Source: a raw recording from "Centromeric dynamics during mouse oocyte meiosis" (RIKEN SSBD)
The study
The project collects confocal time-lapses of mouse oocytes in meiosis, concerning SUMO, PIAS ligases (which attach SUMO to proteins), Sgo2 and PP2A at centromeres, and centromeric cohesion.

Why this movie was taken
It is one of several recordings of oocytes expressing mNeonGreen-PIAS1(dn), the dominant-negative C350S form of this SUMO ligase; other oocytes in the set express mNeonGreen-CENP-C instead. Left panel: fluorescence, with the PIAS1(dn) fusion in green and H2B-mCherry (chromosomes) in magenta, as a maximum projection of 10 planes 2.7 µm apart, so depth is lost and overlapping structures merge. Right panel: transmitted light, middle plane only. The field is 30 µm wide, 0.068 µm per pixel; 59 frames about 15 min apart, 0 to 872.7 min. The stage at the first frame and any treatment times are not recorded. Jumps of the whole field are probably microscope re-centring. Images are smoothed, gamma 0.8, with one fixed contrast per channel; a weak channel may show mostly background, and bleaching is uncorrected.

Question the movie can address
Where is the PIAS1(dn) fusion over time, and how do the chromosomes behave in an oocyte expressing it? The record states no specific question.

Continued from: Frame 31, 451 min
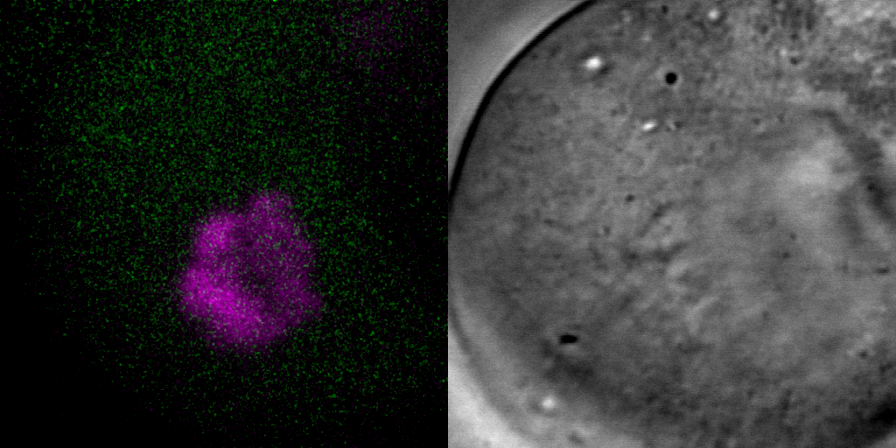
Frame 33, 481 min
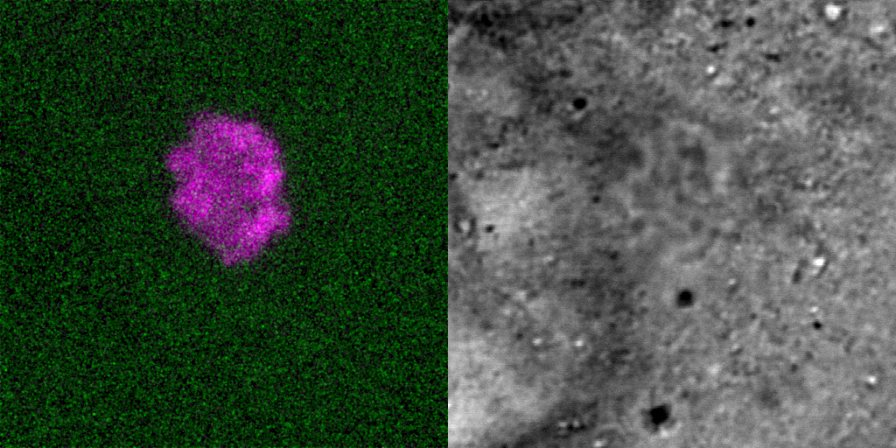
The oocyte has probably finished separating its homologues, and the field now seems to follow the other set, the one retained in the oocyte. At 466 min a strong H2B-mCherry mass lies about 28–30 µm from a faint patch at the opposite edge, with a dark, curved furrow-like boundary between them. This fits the two sets lying on either side of the division with the view re-centred on the oocyte's own, though their identities cannot be proved across the jump. The 451 min rosette, in smooth cytoplasm inside a rounded edge, was then more likely the polar body set.

By 481 min this set is a lobed rosette about 8 by 10 µm, within granular cytoplasm, with individual chromosome profiles in the transmitted plane. Its total H2B-mCherry is about half of that of the bivalents before anaphase, as expected of one of two sets. It stays condensed, and PIAS1(dn) is not concentrated there; its haze is, if anything, slightly dimmer over the chromosomes, so no import-competent nucleus has formed. In other mouse oocytes, chromosomes pass straight to meiosis II without interphase; that is probably beginning here. No centromeric foci appear.

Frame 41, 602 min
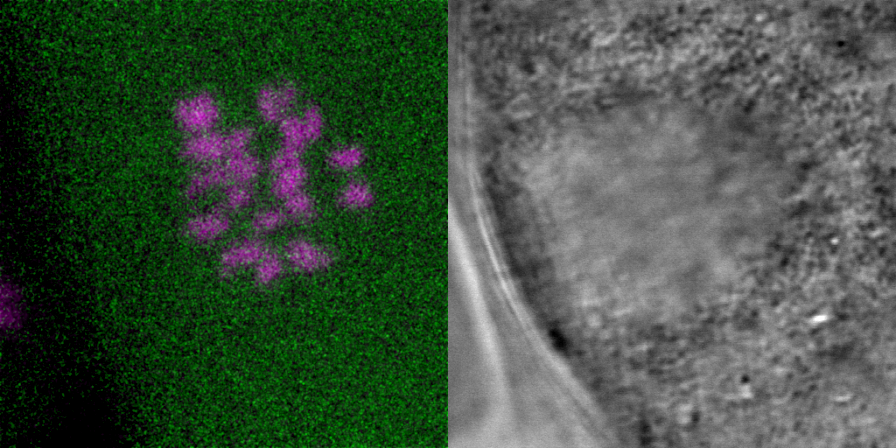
The oocyte has entered meiosis II without interphase, and its retained chromosomes have resolved from the rosette into a prometaphase II array. The rosette opens at 497 min, disperses by 527 min with one outlier, and becomes a rounded array about 13 µm across by 557 min. Some 19–20 compact bodies can then be told apart, mostly smaller than the earlier bivalents. That fits 20 sister-chromatid pairs still held by centromeric cohesin, though sisters are not resolved and overlap prevents an exact count.

A growing meiosis II spindle probably spreads them: the granule-poor zone becomes more distinct, about 16 µm across, with faint streaks by 587 min. The bodies then blur and regroup without forming a plate; their H2B-mCherry dims mostly because it spreads over a larger area, which fits a shift in depth.

An H2B-mCherry patch beyond the oocyte edge at 602 min is probably polar body chromatin, supporting completed extrusion. The PIAS1(dn) haze ends at that edge and is now clearly brighter than at 481 min, probably because the oocyte keeps making the fusion, yet it still forms no centromeric foci.

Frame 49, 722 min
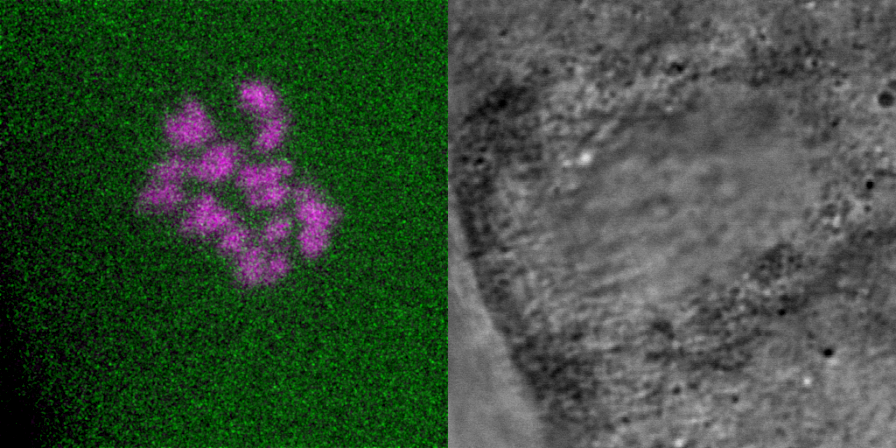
The oocyte is still building its meiosis II spindle and has begun to gather its chromosomes across it, but has not formed a stable metaphase II plate. The array stays about 13–15 µm across: a slanting band at 647 min reopens into a rounded array by 662 min, with some 18–19 bodies still distinguishable at 677 min. By 722 min these have merged into fewer, larger clumps, mostly in a band about 9–10 µm deep with a pair left off one side.

Faint streaks in the granule-poor zone run across that band and beyond the chromatin, and the zone lengthens along them. This fits a more bipolar spindle pulling on sister kinetochores, although tilt could alter the band's shape.

The count never rises toward 40, so widespread sister separation is not evident, though a few loose sisters could be missed. H2B-mCherry partly brightens again, favouring depth over bleaching for the earlier dimming. PIAS1(dn) remains diffuse, without centromeric foci.

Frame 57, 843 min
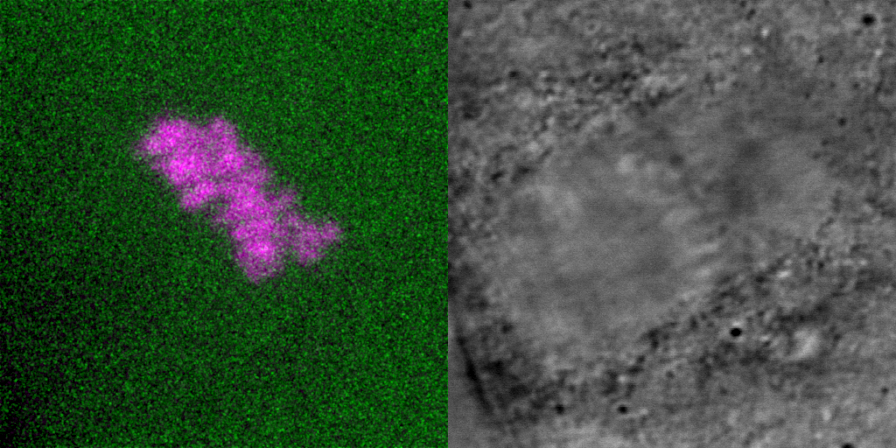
The oocyte has made its clearest metaphase II-like plate so far, after nearly two hours of gathering and losing order. Its chromosomes gather by 737 min, loosen with outliers first on the inner and then the cortical side, and include several slim, roughly parallel bodies at 797 min. They reopen around a gap at 828 min, then by 843 min form a band about 13–14 µm long and mostly 5–6 µm deep, with one clump still protruding inward. Repeated attachment correction followed by more balanced pull on sister kinetochores would explain this; because the change takes only 15 min, a spindle turning edge-on may contribute.

The granule-poor zone now extends as broad lobes on both sides of the plate, supporting a bipolar spindle, with its inferred axis pointing steeply toward the cortex. The chromosomes stay together with no clear sister separation, although overlap prevents counting. PIAS1(dn) remains diffuse, without centromeric foci. One frame cannot establish a stable metaphase II arrest.

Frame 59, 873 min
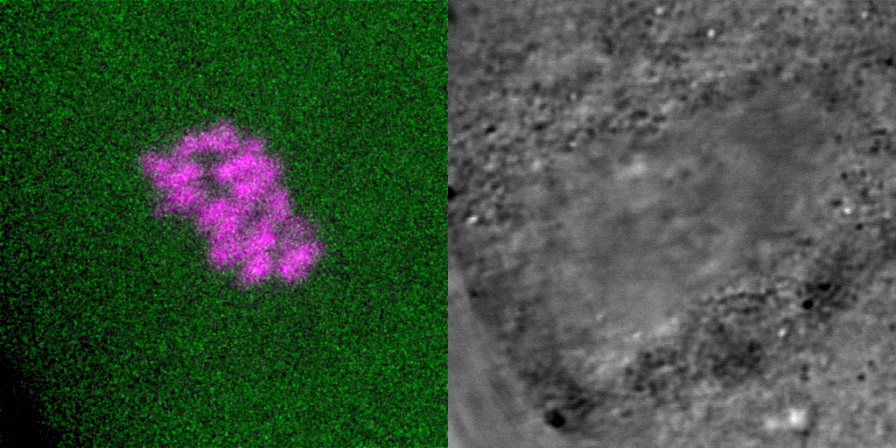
The oocyte stays in meiosis II with its chromosomes gathered near the spindle equator, but the tight plate does not hold. By 858 min the inward clump has joined the band, as expected if its attachments became balanced. By 873 min the band is still about 13 µm long but has broadened to about 7–9 µm, with gaps of 1–2 µm in its cortical half. An unstable alignment would do this, but so would a hollow plate tilting toward the viewer. The granule-poor zone still extends on both sides, so a bipolar spindle probably persists.

The gaps do not divide the chromatin into two sets moving apart, so anaphase II is not evident. In other mouse oocytes, cytostatic factor holds metaphase II until fertilization; this recording ends too soon to show such an arrest.

PIAS1(dn) remains a diffuse cytoplasmic haze, now several times brighter than in early prometaphase I but steady since about 630 min, as if new synthesis were balanced by loss. Its only strong localisation was nuclear, before envelope breakdown, and no centromeric foci were detected. One oocyte cannot show that the fusion causes the unsteady alignment.

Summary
At the start, the oocyte's germinal vesicle holds PIAS1(dn) around weakly labelled chromatin, part of it forming a rim around a large nucleolus. Between 0 and 15 min the envelope breaks down, the fusion falls almost to background, and the nucleolus starts to disassemble. Chromatin condenses into separate bivalents by 60 min, which spread into a gapped ring or shell by 90 min, probably over an unlabelled spindle. Between about 166 and 211 min bivalents increasingly stretch along one axis, as expected when opposite poles pull homologues still linked by chiasmata. Congression then comes and goes (226–376 min), nearest to a plate at 361 min, while the array drifts from about 17 to 12 µm from the cortex (316–421 min). Smaller, more numerous bodies appear at 421 min and a cortical protrusion at 436 min, so anaphase I and polar body extrusion probably begin here. The retained rosette carries about half the earlier H2B-mCherry and shows no re-formed nucleus. The chromosomes enter meiosis II directly, with about 19–20 bodies at 557 min. They form the clearest plate-like band at 843 min, which broadens by 873 min. No anaphase II is evident.

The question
The movie answers partly. PIAS1(dn) fills the germinal vesicle at 0 min, is at its minimum at 30–60 min, then rises as a diffuse cytoplasmic haze to a plateau near 630 min. No centromeric foci appear at any stage, although mNeonGreen-CENP-C foci are obvious in other oocytes of the set; a small bound pool could still hide under the nucleoplasm or haze. Chromosome behaviour is descriptive but fairly complete: prometaphase I (60–406 min), probable homologue separation (421–436 min), and meiosis II alignment (843–873 min). Correct segregation cannot be judged, because overlap and re-centring hide one set. No widespread sister separation is seen, but sisters are unresolved. No effect can be assigned to PIAS1(dn) from this oocyte alone.

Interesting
1. The oocyte probably entered anaphase I, about 7 h after envelope breakdown, without a stable plate in the 15-min samples. Two other PIAS1(dn) oocytes also reached meiosis II, whereas three CENP-C oocytes still held bivalents when their recordings ended at about 14 h. PIAS1(dn) may let anaphase begin more readily, or CENP-C expression or culture may delay it; mouse oocytes also tolerate a few misaligned bivalents (PMC3898714). Confidence is low. Securin or cyclin B1 reporters beside wild-type PIAS1 and uninjected controls would test this.

2. The cytoplasmic PIAS1(dn)-channel haze rises several-fold from 60 to about 630 min. A second PIAS1(dn) oocyte does the same and CENP-C oocytes show no such rise, so continued synthesis is likelier than autofluorescence, although contrast differs between movies and depth shifts contribute. Confidence is moderate. Cycloheximide and whole-oocyte intensity measurements would test it.

3. The array approached the cortex sideways, with its axis roughly along the cortex at 376 min, an hour before the protrusion. The spindle may have turned and advanced after anaphase onset, as post-anaphase migration in other mouse oocytes would allow (PMC6168559), or a nearer cortex lay above or below this plane. Confidence is low. Whole-oocyte imaging with tubulin and actin markers would show which.

